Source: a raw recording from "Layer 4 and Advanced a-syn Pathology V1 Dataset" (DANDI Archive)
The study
Alpha-synuclein preformed fibrils, which seed Lewy-like aggregates, were injected into mouse primary visual cortex (V1). Neuronal calcium was imaged there in vivo, in layer 4 at 3-6 months and in another mouse line at an advanced stage of pathology.

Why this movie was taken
It is one of many runs, not chosen for its content. It is a spontaneous activity run in live Scnn1a-Cre:GCaMP8s mouse 1269, 3 months after injection; fibril or control is not stated. GCaMP8s, mainly in layer 4 excitatory neurons, brightens when they fire and does not label aggregates. Left: two-photon fluorescence, fixed contrast. Right: dF/F of the same field against each pixel's 30th percentile in this clip, black 0% to white +137%; steadily bright cells can look dark here. Fine speckle is noise; embossed edges are tissue motion. The clip is 150 frames over 0-59.6 s, from raw frames 701-1300 of 3000 (10 Hz), 4 averaged per frame (0.4 s), so fast events are blurred. Frames were rigidly aligned (largest shift 9 px), downsized and smoothed; bleaching is uncorrected. Scale not recorded; orientation may be rotated or mirrored.

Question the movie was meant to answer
What spontaneous activity do layer 4 neurons in this field show, in which cells and when?

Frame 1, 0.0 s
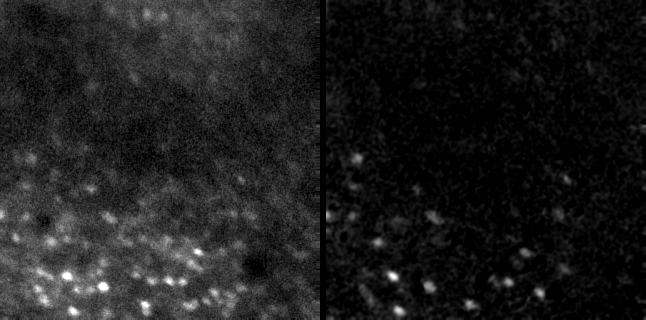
These are layer 4 excitatory neurons in the visual cortex of a live mouse, the cells that normally receive visual thalamic input, amplify it through connections among themselves and pass it mainly to layer 2/3. When such a neuron fires, calcium enters through voltage-gated channels and GCaMP8s brightens, then dims over a fraction of a second to seconds as calcium is cleared, so a burst outlasts its spikes. Without a set stimulus, firing should reflect ongoing thalamic and recurrent drive and the animal's arousal. The wider study asks whether seeded alpha-synuclein pathology alters this activity, but this mouse's treatment is not given and aggregates are unlabelled.

The network is already active: about a dozen neurons stand above their own baselines, most strongly a few in the densely labelled part of the field, with weaker ones scattered at its margin. Other somata there are bright in raw fluorescence yet dark in dF/F, so they are probably resting with high indicator expression or resting calcium. The rest of the field has few distinct somata and hazy signal, perhaps because the plane leaves the labelled layer. Round dark gaps are probably blood vessels. One frame cannot show whether the active cells fired together or are at different stages of separate transients.

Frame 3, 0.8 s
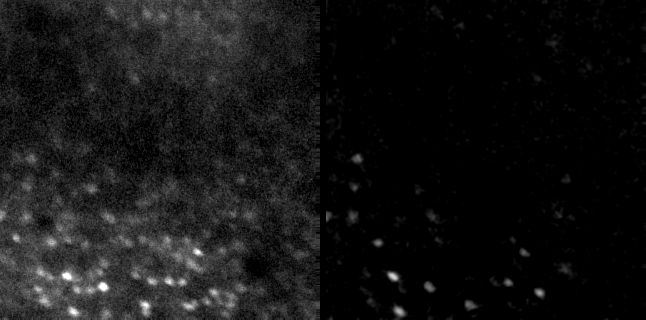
The same dozen or so layer 4 neurons stay above their baselines, and no clear new cell joins them. The strongest, in the densely labelled zone, and its neighbours keep their signal across 0.8 s. GCaMP8s usually loses much of a single-spike response within that time, so these cells are probably still firing or clearing calcium from larger bursts. A slow drift in focus or bleaching could also hold them above a baseline set later in the clip, so the earlier "already active" is less certain than it sounded.

By 0.8 s most of these neurons read somewhat lower, but the haze between them falls too, even where few somata are labelled. A shared drop in neuropil activity could do this, as axons and dendrites fall quiet together, but so could a small change in focus or illumination. The dimming therefore cannot be read as these neurons ending their transients together. The ranking among the cells barely changes, so there is no sign yet of a synchronous burst or of activity passing between neighbours.

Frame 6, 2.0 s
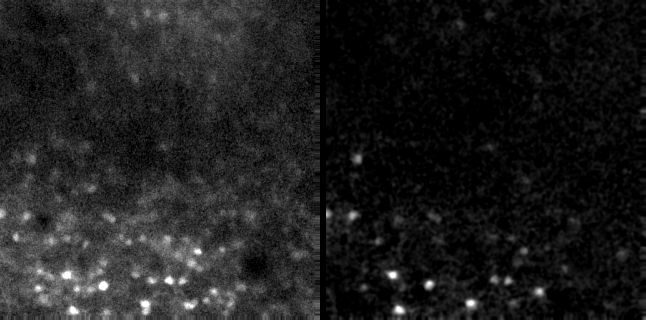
The layer 4 neurons now begin to part ways, as expected if they fire partly independently. The strongest cell in the dense zone brightens by 1.2 s and stays high, while its neighbour and another cell further along climb more gradually to 2.0 s. A weakly active soma beside an already active one also becomes clearer. Meanwhile a cell just above the strongest one fades steadily, and one at the sparse margin sinks almost to background. The climbing cells are probably adding spikes faster than they clear calcium, and the fading ones have probably slowed or stopped firing.

The haze rises across the field too, reversing the dip at 0.8 s. The somata were smeared then and are rounder now, so brain movement or a focus change probably contributed to that dip, though returning neuropil activity could add to the recovery. This shared rise may inflate the gains, but it cannot explain cells that fade against it. Activity still shows no clear spread from cell to cell.

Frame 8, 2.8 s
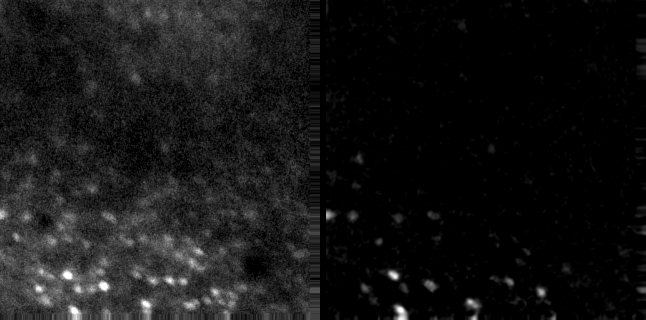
The strongest layer 4 neuron in the dense zone stays near its peak, probably because it keeps firing, while its bright neighbour stops climbing and falls. Most of that drop comes by 2.4 s, when somata are still fairly compact, and the strongest cell does not share it, so the neighbour has probably slowed or stopped spiking and is clearing calcium. The active cell out at the sparse margin also fades steadily. A weak soma beside the strongest pair brightens slightly against the falling haze, but this is too small to call an onset.

By 2.8 s the haze sinks across the field and many somata smear along the same diagonal. The brain has probably shifted, perhaps because the mouse moved, which would blur and defocus the cells. The late, shared dimming is therefore weak evidence for a network-wide silence, although quieter neuropil may contribute. Differing time courses in adjacent cells still favour partly independent firing.

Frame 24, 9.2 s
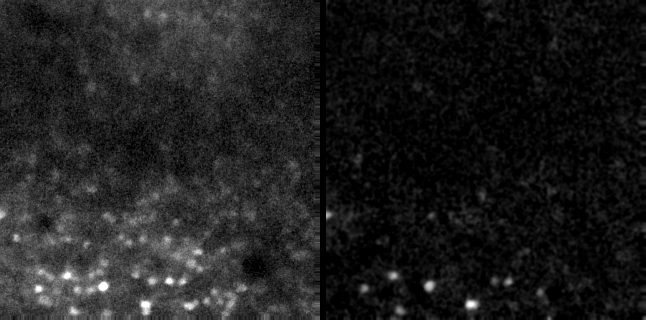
The layer 4 neurons now change places in the ranking, with the most active cells handing over to others. One cell in the dense zone gives the clearest onset so far: weak at 4.0 s, it jumps by 4.8 s, stays high at 6.0 s and fades by 7.2 s, as expected if a burst loaded it with calcium that was then cleared. Two adjacent, weakly labelled cells at the sparse margin brighten together at about the same time and fade similarly, perhaps through shared input, though overlapping signal is possible.

The strongest pair drops mostly between 6.0 and 7.2 s, while two other cells nearby climb over 7.2-9.2 s and become the brightest, probably through repeated spiking. Somata are compact and the haze has recovered by 4.0 s, so motion cannot easily explain these opposite changes, and the dimming at 2.8 s was probably mostly motion. Nothing shows the falling cells driving the rising ones.

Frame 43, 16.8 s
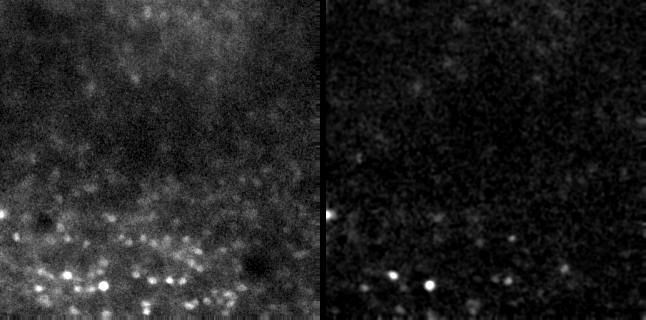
The layer 4 neurons keep trading places, and by 16.8 s the strongest signal is concentrated in fewer cells. Of the two most active at 9.2 s, one falls in steps, losing over half its signal by 14.4 s and about three quarters by 16 s. That is slower than GCaMP8s normally clears a single response, so its firing probably tapered off. A soma touching it jumps at 11.6 s and stays active as the first fades, so even abutting cells fire on their own schedules. The other leader dips at 12.8 s, then climbs to the brightest level in the field by 15.6-16.8 s, probably through repeated spiking. It is matched by a cell cut by the field's edge, which climbs through the whole interval.

Nearby cells follow other schedules. One jumps by 10.0 s and fades over the next several seconds, as after a burst. Another, farther along the dense zone, dims only moderately by 12.8 s, then more than doubles in a single 0.4 s step at 14.0 s and fades over about 3 s. The haze also rises at 14.0 s, but the cell stays bright once it falls again, favouring a real burst. Several cells peak more than once, at unmatched times, so intermittent, partly independent firing fits better than a shared burst.

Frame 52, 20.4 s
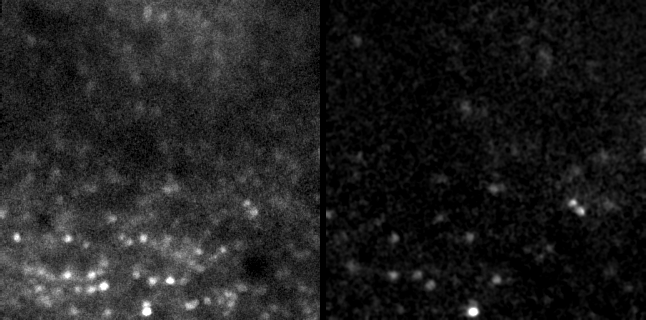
The layer 4 neurons hand over activity again, with several cells starting at staggered times as the brain itself begins to move. In the dense zone a weak cell jumps between 17.6 and 18.0 s, peaks by 19.2 s and fades, as after a burst. Another dense-zone cell appears at 18.4 s. A third starts weakly at 18.0 s, doubles at 19.2 s and becomes the brightest by 20.0 s, probably by adding spikes faster than it clears calcium. A cell near the large vessel-like gap peaks briefly at 19.2 s. The two strongest cells at 16.8 s weaken from about 18.8 s.

Between 17.6 and 19.6 s the tissue slides sideways by roughly one soma width, then partly returns. An active cell at the very edge of the field drops to nothing at 19.6 s because it is carried out of view, and it partly reappears at 20.0 s, so that drop is not a pause in firing. Between 19.2 and 20.0 s several sparse-margin cells appear together, including an adjacent pair that strengthens by 20.4 s. Shared input, perhaps linked to the mouse moving, could recruit them, but the shift may also bring different cells into focus. These clustered onsets are therefore weak evidence for coordination.

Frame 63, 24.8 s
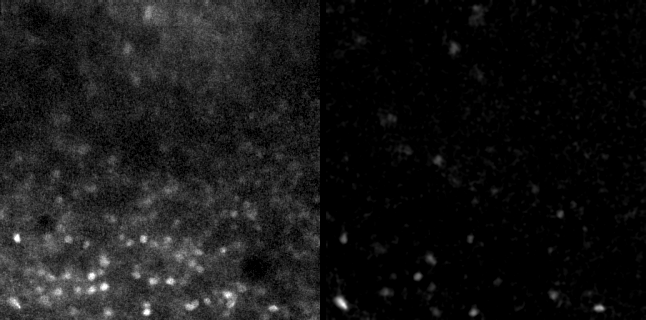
The set of layer 4 neurons in view changes over this interval, and a lasting shift of the brain is probably a large part of the reason. The adjacent pair at the sparse margin dims by 21.2 s and nearly disappears by 22.0 s, while the strongest dense-zone cell fades more gradually. Somata smear at 22.0-22.4 s and again at 23.6 s while the tissue is displaced, so that near-silence is partly motion. When somata sharpen by 24.0 s, the leaders of the first 18 s stay weak, including one that had held steadily bright throughout. Even the faint texture of inactive tissue no longer quite matches the earlier field, so the plane has probably settled at a slightly different depth or tilt. Depth shifts of several microns are known in awake mice and can mimic activity changes (PMC7318612).

From 22.8 s other cells brighten far apart, including one beyond the sparse margin and two at the edges of the dense zone that strengthen through 24.8 s. Arousal accompanying the movement could recruit them, but the new plane may simply expose them. A clearer transient comes from one dense-zone neuron that peaks at 23.2 s and fades by 24.8 s, as after a brief burst.

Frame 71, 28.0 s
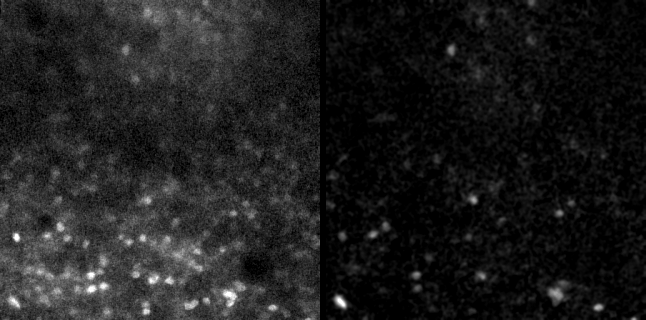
The layer 4 neurons hand over again, this time with somata staying compact and the brain still, so these opposite changes are probably real calcium signals. The two cells at the edges of the dense zone that rose by 24.8 s now separate. One stays the strongest in the field through 28.0 s, probably by continued spiking, while the other holds until 26.8 s and then loses about a third. Their divergence suggests that their firing is at least partly independent.

A dense-zone neuron peaks around 25.2-26.0 s and dims over about 2 s, as calcium clears. Meanwhile a cell or tight group beside the large vessel-like gap brightens by 26.4 s and stays high. One sparse-margin cell climbs gradually from 26.0 to 28.0 s, and a dense-zone cell climbs from 26.8 s, both probably adding spikes. Two neighbours beside the smaller gap light up together by 26.4 s at similar strength. The first then keeps climbing while the second lags, so a shared input may have started them, but something private to the first sustained it.

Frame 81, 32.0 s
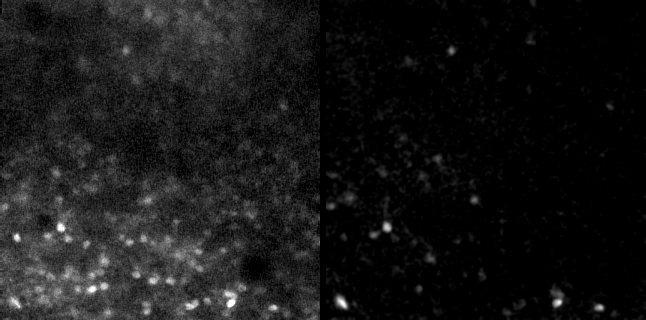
The layer 4 neurons keep firing in staggered bouts, shown best by the two neighbours beside the smaller gap. Both climb in parallel to 30.0 s, the second at less than half the level of the first, with the first stepping up sharply at 29.6 s. Then they part: the first fades to about a third of its peak by 31.6-32.0 s, while the second dips at 30.8 s and doubles by 31.6-32.0 s, probably with a new burst. Their shared climb suggests a slowly varying common drive. The later lag of about 1.6 s is far longer than the milliseconds a direct synapse needs, so it gives no sign that one triggers the other.

Two dense-zone neurons also peak in turn, one at 28.4-30.0 s and another, active before, jumping again at 30.4-30.8 s, each then fading. Beside the large vessel-like gap, one compact soma emerges from the diffuse signal by 31.2 s, favouring a tight group over a single cell.

The haze drops widely from 31.6 s, through quieter neuropil or a change in focus or illumination, so the late fading is partly uncertain; the second neighbour's rise against it is not.

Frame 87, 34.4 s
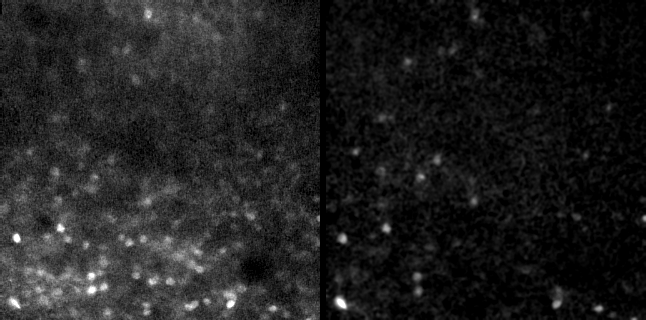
The layer 4 neurons hand over again, with new cells firing while others wind down. Across the smaller gap from the cell that jumped at 31.6-32.0 s, another neuron goes from barely visible to clear by 32.8 s and stays bright through 34.4 s, probably by repeated spiking. The cell that jumped shows no clear decline over these 2.4 s, fluctuating with the haze around a high level, so it probably keeps firing. A fainter soma beside it fades almost to background. The compact soma beside the large vessel-like gap also weakens, but the strongest cell at the field's edge stays high.

In the dense zone, two adjacent neurons rise by 33.6 s and strengthen together by 34.4 s, perhaps through shared input. A sparse-margin cell also becomes distinct beside one already active.

The haze sinks at 33.2 s and recovers by 34.4 s while somata largely hold their places, so neuropil activity or a slight focus change could be responsible. The returning haze may inflate the late rises, but not the opposing fades.

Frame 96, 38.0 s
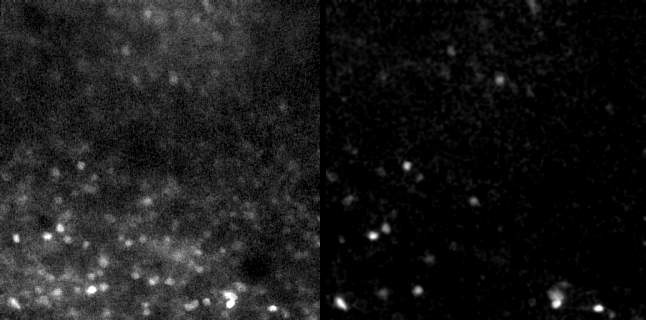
The layer 4 neurons hand over again, with the clearest new burst beside the smaller gap. A soma only faintly visible there at 34.4-36.8 s jumps between 37.2 and 37.6 s to become one of the brightest and stays high at 38.0 s. Its close neighbour peaks at 35.6 s and then declines unevenly, while the active cell on the gap's other side loses most of its signal by 35.6 s and stays weak. The adjacent dense-zone pair also splits: one cell is nearly gone by 35.6 s while the other persists, so any shared input behind their joint rise was brief.

At the far side of the sparse zone one neuron appears by 36.8 s, and just beyond the dense zone another jumps at 37.6 s; both remain distinct. Near the large vessel-like gap, the tight group brightens again and a separate cell strengthens by 36.8 s, probably through renewed spiking.

The brain is displaced again at 35.2-36.8 s, blurring somata, so the changes inside that window may partly reflect a moving plane. Both the clearest burst and the 37.6 s onset come after it has settled, and the haze then falls sharply while these compact signals hold, favouring real firing.

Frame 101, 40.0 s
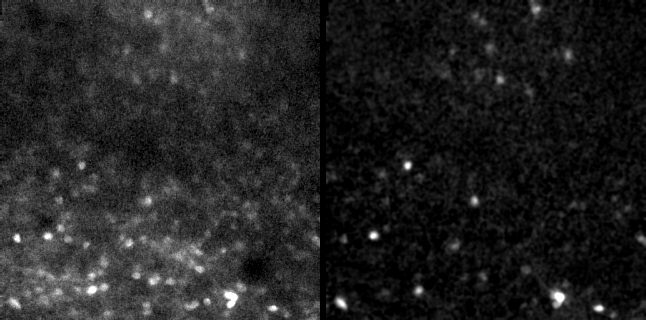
The layer 4 neurons mostly sustain the activity already under way, while the tight group beside the large vessel-like gap recruits another cell. Its soma that was brightest at 37.2-38.0 s has already weakened by 38.8 s, when the part touching it nearly doubles by 39.2 s and stays high, so the group takes on a two-lobed shape. That is too abrupt and local for the slow rise in haze, and the two lobes follow opposite courses, so at least two neurons are probably firing here in partly independent bouts. The two neurons that emerged by 38.0 s beyond the dense zone strengthen by 38.8-39.6 s and then hold, probably because continued spiking balances calcium clearance. Beside the smaller gap, one cell stays bright while its close neighbour fades almost completely by 40.0 s, another sign that adjacent cells stop independently.

At the sparse margin, two separated cells become clearer by 38.8 s and a third by 39.6 s, while one that was active fades. Shared input could recruit the first two, but the haze, after dipping at 38.4 s, rises across the field to 40.0 s. Returning neuropil activity or a focus change may therefore exaggerate these weak gains, though not the opposing fades.

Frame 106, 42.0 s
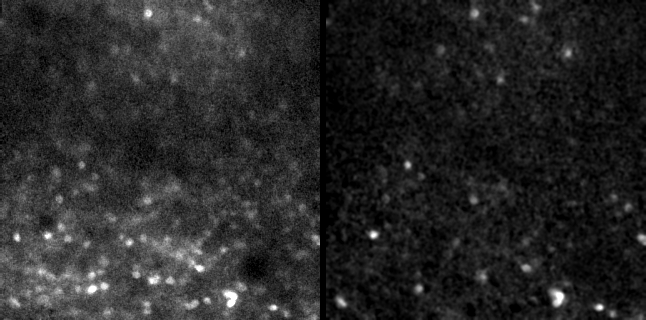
The two layer 4 neurons beyond the dense zone now wind down together, after emerging within about a second of each other and holding together. From 40.0 to 42.0 s each loses roughly a third of its signal, smoothly, while somata stay compact. That is slower than GCaMP8s usually clears one small response, so their spiking probably tapered off rather than stopping. Their matched rise and fall could reflect a slowly varying shared drive, but one episode could also be coincidence.

Other cells do not follow them. The tight group beside the large vessel-like gap stays bright, so its earlier jump was probably the start of sustained firing, and a neuron on the near side of that gap climbs gradually to 42.0 s. Another dense-zone cell fades mostly by 41.2 s. At the sparse margin, one cell becomes distinct by 40.8 s and persists while its neighbour weakens; a third dips, then recovers by 42.0 s.

The haze rises at 42.0 s, so the smallest late gains are uncertain.

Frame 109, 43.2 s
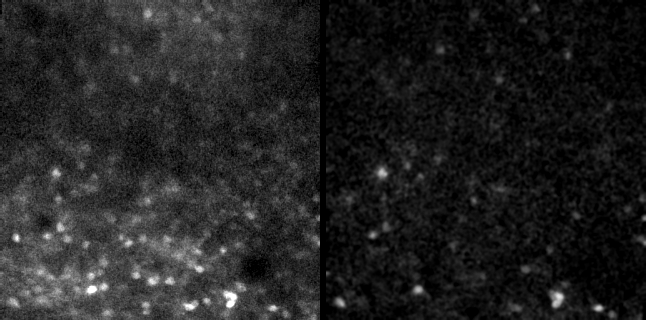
One layer 4 neuron, at the edge of the dense zone facing the sparse region, begins a new bout as most other active cells dim. Its signal is faint and diffuse at 42.4 s, clearer at 42.8 s and compact and strong by 43.2 s, probably through a burst or added spikes. An active cell close by loses over a third of its signal by 42.4 s, before somata smear, and about half by 42.8-43.2 s, so its firing had probably slowed sharply as it cleared calcium.

Somata smear at 42.8 s, so the brain probably moved. The strong cell beside the smaller gap drops across that moment, and several sparse-region cells dim together. They stay weak once somata sharpen, which fits calcium clearance, but a lasting shift in plane could also dim them, so this is weak evidence for coordinated silence. The tight group beside the large vessel-like gap weakens only modestly, while one dense-zone cell is slightly brighter by 43.2 s, so firing has not stopped throughout the field.

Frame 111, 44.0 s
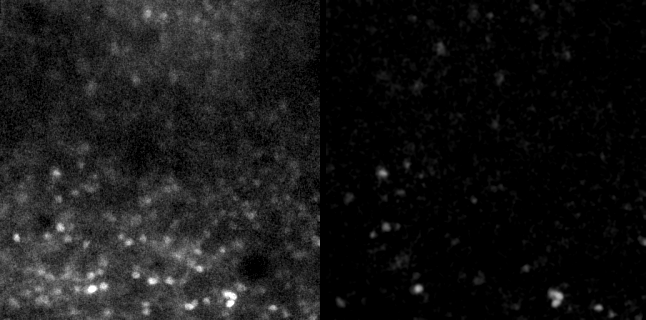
The layer 4 neurons mostly wind down over this interval, and the clearest exception is a handover beside the smaller gap. One of two adjacent cells there fades by 43.6 s while its neighbour brightens, then stays clear at 44.0 s. Somata remain fairly compact, and such close cells should share most motion, so the neighbour probably added spikes as the first slowed or stopped.

The neuron that began a bout at the edge of the dense zone facing the sparse region dims gradually after 43.2 s, so it probably fired a short burst and is now clearing calcium. A dense-zone cell at the field's edge drops faster, losing more than half its signal by 44.0 s. The tight group beside the large vessel-like gap and another dense-zone neuron hold through 43.6 s and weaken only partly by 44.0 s, so some spiking probably continues in them.

The haze falls in two steps across the field, most deeply by 44.0 s. Quieter neuropil or a slight focus change could cause this, so the weaker fades are not good evidence for coordinated silence.

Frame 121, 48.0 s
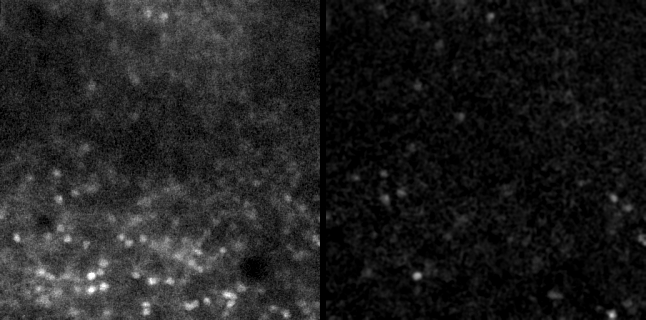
The layer 4 neurons hand over once more, most cleanly between two adjacent dense-zone cells. One was among the strongest at 44.0 s and fades in steps, mostly by 46.8 s. Its neighbour appears faintly at 44.8 s, matches it by 45.2-46.0 s and leads the field by 46.8-47.2 s, dipping only slightly by 48.0 s. This climb over about 2 s suggests repeated spiking rather than a single brief burst, and the overlap gives no evidence that one cell drives or silences the other.

The tight group beside the large vessel-like gap dims gradually to a remnant, so its sustained bout probably tapered off. The active cell beside the smaller gap also winds down, as does the one at the edge facing the sparse region, near which two weak cells become distinct by 46.8 s. Beyond the large gap, a separated pair emerges around 45.2 s and persists, and another cell strengthens from 46.0 s.

The haze rises late while somata stay compact, so it may inflate the weaker gains but cannot explain the fades.

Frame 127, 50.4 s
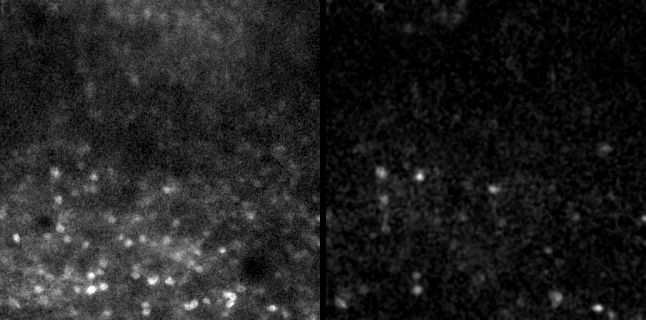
The layer 4 neurons hand over again, this time with several cells starting within about a second in one neighbourhood. Around 49.2 s, a cell at the edge of the dense zone facing the sparse region brightens, as does another farther along it, and both persist to 50.4 s. Between them, a third stays faint until 50.0 s, then leads the field by 50.4 s, probably after a burst. At 48.8-49.2 s the diffuse signal between the somata around the first and third rises by about 5% while that of the far sparse region falls. This could be local neuropil receiving the input that recruits them. One weak cell in this cluster fades by 49.2 s while its close neighbour stays active, again pointing to partly independent firing.

The previous leader dims, mostly by 48.8 s, as the cell directly beside it brightens and holds. Beyond the large vessel-like gap, the separated pair fades by 48.8 s; the tight group beside the gap partly revives by 50.4 s.

The brain does not move sideways here, but sparse-region cells dim as the new cells appear, so a small change in depth could contribute to this regrouping.

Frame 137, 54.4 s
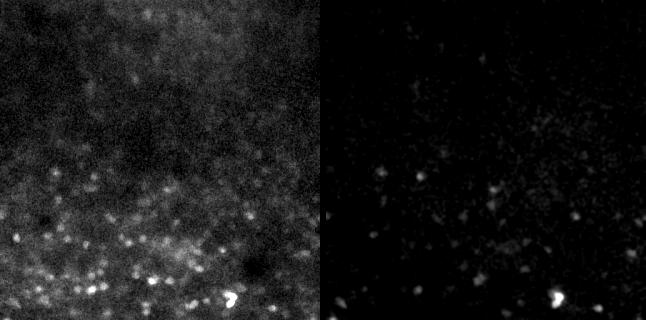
The tight group of layer 4 neurons beside the large vessel-like gap enters a new bout, its brightest so far though no wider than the one at about 40 s, while most other active cells hold or wind down. One soma there brightens from 50.4 to 51.6 s. By 53.2 s the signal spreads again into a bright, curved shape, so at least one touching neighbour has probably joined, perhaps through shared input, though overlapping light could mimic this. The group stays bright at 54.4 s as the haze falls sharply, favouring repeated spiking over a shared rise.

Elsewhere, the cell that led at 50.4 s holds to about 52.8 s, then dims. One neuron farther along peaks at 51.2 s and weakens, and a soma just beside it emerges by 53.2 s and persists. Beyond the large gap, a cell starts at 53.2 s and keeps strengthening. A dense-zone cell becomes clear by 51.6 s, with a ring-like outline by 52.4 s, as expected when GCaMP fills the cytoplasm but not the nucleus.

The thread seen below one soma at 50.4 s is gone by 51.2 s, so it gives little support for a dendrite.

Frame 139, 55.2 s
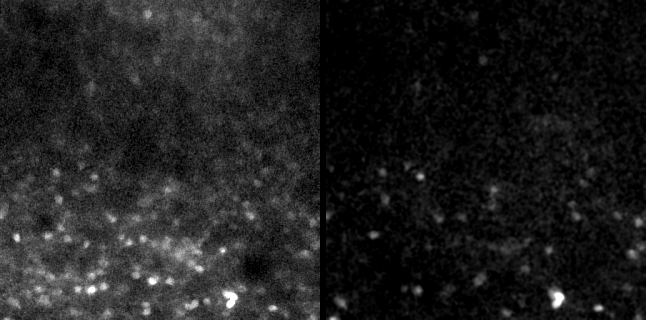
The tight group of layer 4 neurons beside the large vessel-like gap sustains its bout, keeping its bright, curved shape through 55.2 s. The group barely changes as the haze first falls and then returns, so its signal is probably maintained by continued spiking in more than one cell, although overlapping light still prevents a count.

A few other neurons strengthen modestly. One on the near side of that gap becomes clearer by 54.8 s and holds, a cell at the field's edge gains gradually, and a soma beside the smaller gap is distinctly brighter by 55.2 s. These cells probably added a few spikes. Meanwhile one sparse-margin cell dims against the rising haze and its brighter neighbour holds, so firing still differs between nearby cells.

Because the haze recovers across the whole field, returning neuropil activity or a slight focus change could inflate the weak gains. They are not good evidence for coordinated recruitment.

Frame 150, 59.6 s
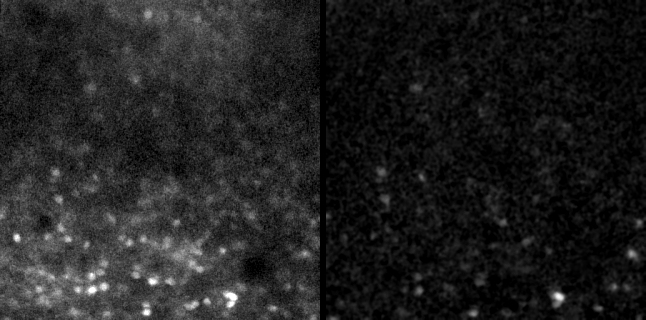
The layer 4 neurons part ways as the clip ends, with many winding down while a few are still climbing. The tight group beside the large vessel-like gap keeps its curved shape but shrinks gradually from about 56 s, to well under half its bright area by 59.6 s. Its core is still about double its baseline, so spiking has probably slowed in part of the group without stopping.

Other cells stop separately. The soma beside the smaller gap fades by 57.6 s, so its rise was brief, while the brightest cell facing the sparse margin and one beyond the group fade more gradually. Against this, a cell beyond the large gap climbs to its highest level by 59.2 s, joined by another near it from about 57.6 s, and a dense-zone soma rises steadily from 56 s, probably by adding spikes. A cell at the field's edge dips, then recovers at 58.8 s. Somata stay compact and the brain is still, favouring real calcium changes.

Across the minute, staggered, recurring bouts in scattered cells predominate, with occasional local co-activity but no clear network-wide burst. The early and late cells are largely different sets, however, and the brain shifted at about 18-24 s between them, so part of that turnover is probably a change of plane. Without known treatment, this says nothing about synuclein's effect.

